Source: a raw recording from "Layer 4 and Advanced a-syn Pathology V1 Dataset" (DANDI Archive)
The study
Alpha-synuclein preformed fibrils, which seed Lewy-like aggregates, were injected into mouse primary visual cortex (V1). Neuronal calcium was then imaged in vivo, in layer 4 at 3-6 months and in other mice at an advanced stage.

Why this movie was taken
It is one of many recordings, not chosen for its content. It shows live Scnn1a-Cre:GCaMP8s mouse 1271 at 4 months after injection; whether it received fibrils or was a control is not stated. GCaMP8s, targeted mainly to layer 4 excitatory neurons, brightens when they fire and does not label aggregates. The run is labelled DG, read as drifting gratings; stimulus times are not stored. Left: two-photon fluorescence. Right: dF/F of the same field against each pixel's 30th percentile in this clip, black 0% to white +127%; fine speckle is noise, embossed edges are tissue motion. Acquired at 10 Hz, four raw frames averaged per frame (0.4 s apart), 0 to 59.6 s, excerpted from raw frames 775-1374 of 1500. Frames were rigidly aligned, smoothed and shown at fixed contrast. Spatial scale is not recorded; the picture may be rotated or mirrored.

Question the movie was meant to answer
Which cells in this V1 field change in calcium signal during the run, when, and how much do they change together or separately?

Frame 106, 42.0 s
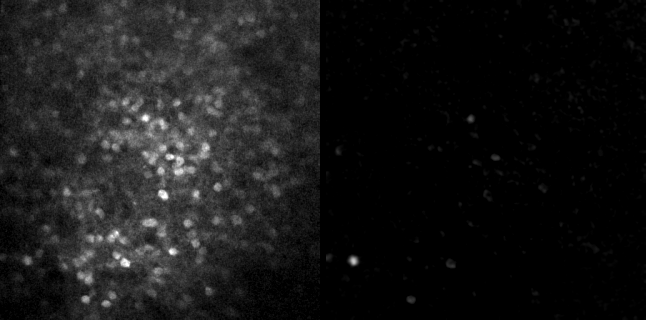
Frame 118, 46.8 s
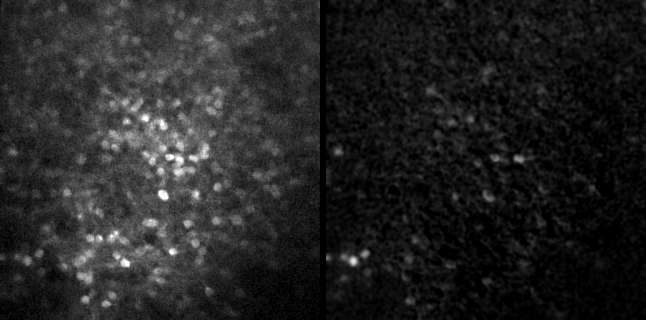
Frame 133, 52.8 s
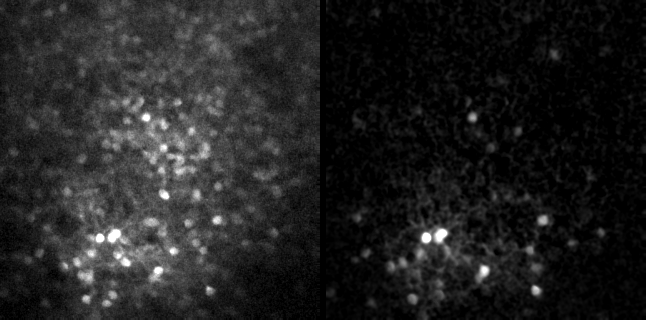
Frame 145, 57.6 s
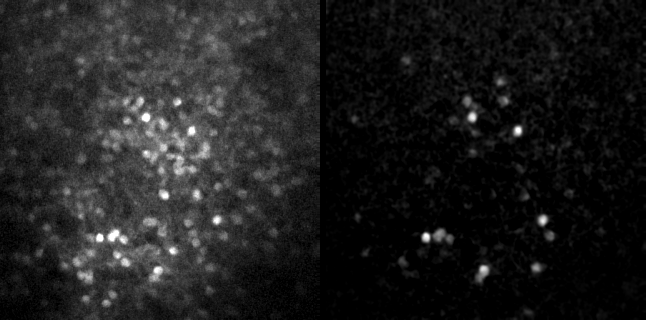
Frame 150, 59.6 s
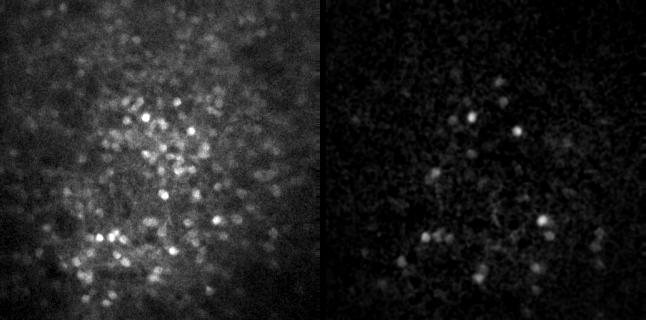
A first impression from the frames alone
Dendrite-like processes and local haze pulse while the strongest soma stays saturated. Seen: thin branches fan out from the group at 49.2 s, and branches and local haze are strong again at 52.8 s but weaker at 52.4 s, while the strongest soma stays at the display limit. Established: small dendrites have a high surface-to-volume ratio and usually clear calcium faster than somata. Inference: the process signal may show separate bursts that the clipped somatic signal hides, or dendritic input events only partly tied to somatic firing. Seeing branches at all in a densely labelled field suggests unusually strong, local activation. Out-of-focus light and field-wide haze are alternatives.

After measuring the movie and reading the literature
Branches flash as nearby neurons fire anew
In one 10-second episode in mouse visual cortex, thin processes around a small cluster of neurons lit up in three brief pulses, and each pulse coincided with new rises in neighbouring cell bodies, so ordinary firing seen through faster-clearing processes is the likeliest reading, although two or three of the brightest cells were too bright on display to check fully.

What could not be tested comes first. Raw unclipped 10 Hz traces are not in this file, parent cells cannot be traced without depth, and the claim that branches follow new somatic rises rather than somatic level failed outside this one episode: in frames 6-118 the level does better, 0.66 against 0.52.

What is seen: filaments fan out from a compact group of neurons in frames 121-124 and return more diffusely in 133-134. Maps drawn from one pulse recover the others above noise, strongly for the 124 and 121-122 maps and less so for the 133 map, while two of two quiet maps stay flat. Motion and focus do not jump. Flicker of several percent is present, but gain and additive corrections agree.

The constant white soma is a clipped display, not a steady cell. In 3 of 3 pulses at least three somata not yet fully clipped step up by 20 percentage points or more in the same frame or pair of frames. The soma at (157,272) goes from 0 to 70% at 121, 70 to 108% at 124 and 85 to at least 119% at 133. Across the 24 frames, branch contrast hardly follows soma level (0.15) but follows soma increments decaying over about 0.8 s (0.92). No circular shift (0 of 23, tau re-chosen each time) and no other window of the clip (0 of 87) does as well. Yet contrast fell in 4 of 11 step frames, and rose slightly at frame 120 before large soma steps.

So the first reader's option of bursts hidden by clipping is favoured, and the option of input events partly independent of firing gets no positive support, though two clipped cells at frame 133 keep it open. Faster-clearing dendrites are the likely mechanism, inferred rather than shown. In V1 layer 5 dendritic calcium is faster than somatic and tightly coupled to it; the nearest layer 4 study shows that neuropil and somata can diverge, so the coupling should not be assumed.

Processing: rigid alignment, 0.4 s averaging and smoothing can blur and merge events, hide delays shorter than a frame and shape the 0.8 s constant; the clipped contrast created the 'constant' soma; the excerpt supplies only one strong episode. Embossing from motion could draw edges, but not long filaments that recur in place (inference).

Clear filaments appear by eye in 1 of 5 other movies, from another mouse, and the map test failed there. Nothing links this to fibrils, as injection status is unknown. The record does not mention it, and no paper was found. Verdict: real, probably ordinary, one episode.

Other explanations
1. Dendritic input events only partly tied to somatic firing, about 8%. For: frame-120 rise before large soma steps; weak correlation with soma level in the episode; somata 100 and 112 are uncheckable at 133. Against: soma steps in 3 of 3 pulses. Needed test: raw unclipped 10 Hz traces of parent cells; cannot be run from this file.
2. Haze or out-of-focus light only, about 7% for the filaments, probably a large part of the diffuse signal. Against: thin structure that recurs across pulses. For: haze has the same timing (best r 0.84), and the 133 pulse is more diffuse.
3. Motion, focus or flicker, about 3% for branches; flicker does contaminate haze in dim frames such as 120 and 128.
4. Filaments belong to other cells or are axons, about 15-20% for at least some; no z-stack. It can be true together with the favoured timing account.
5. Fibril pathology: untestable, injection status unknown.

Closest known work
Nearest opened: PMC6974354 (passages), awake mouse V1 layer 5, GCaMP6s. Same: 'rise and decay kinetics of calcium events were slower in the soma than in the dendrites'; peaks correlate 0.85-0.92 between compartments; only 1.4% of tuft events lacked a somatic event. Differs: layer 5 apical dendrites of identified cells, two planes. Left as new here: only that the picture is seen in an Scnn1a-Cre GCaMP8s field, in one episode, without identified parent cells.

PMC6971207 (opened, passages): Scnn1a-Cre L4 of V1, GCaMP6f, one-photon; reads neuropil as dendritic, and finds neuropil and somatic responses change in opposite directions with familiarity. This warns that L4 neuropil need not simply follow somata. Differs: population level, no branches.

PMC10060165 (abstract only): jGCaMP8 sensors, very fast and sensitive. PMC5519560 (abstract only): L2/3 V1 neuropil responses to gratings, more reliable than neighbouring somata.

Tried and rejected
Went against the reading: increments do not beat soma level outside the episode; branch contrast fell in 4 of 11 step frames; frame-120 branch rise leads the soma steps; cross-pulse maps failed in rec_16239248; the 133 map recovers frame 121 only weakly.

Dropped: an apparent one-frame haze lead, since frames 120 and 128 are low-gain frames. First regression was partly circular because skirts contained haze; redone with haze subtracted. First cross-movie run gave no output; rerun. The ring-haze score did not separate filaments from blurred cells, so frames were inspected.

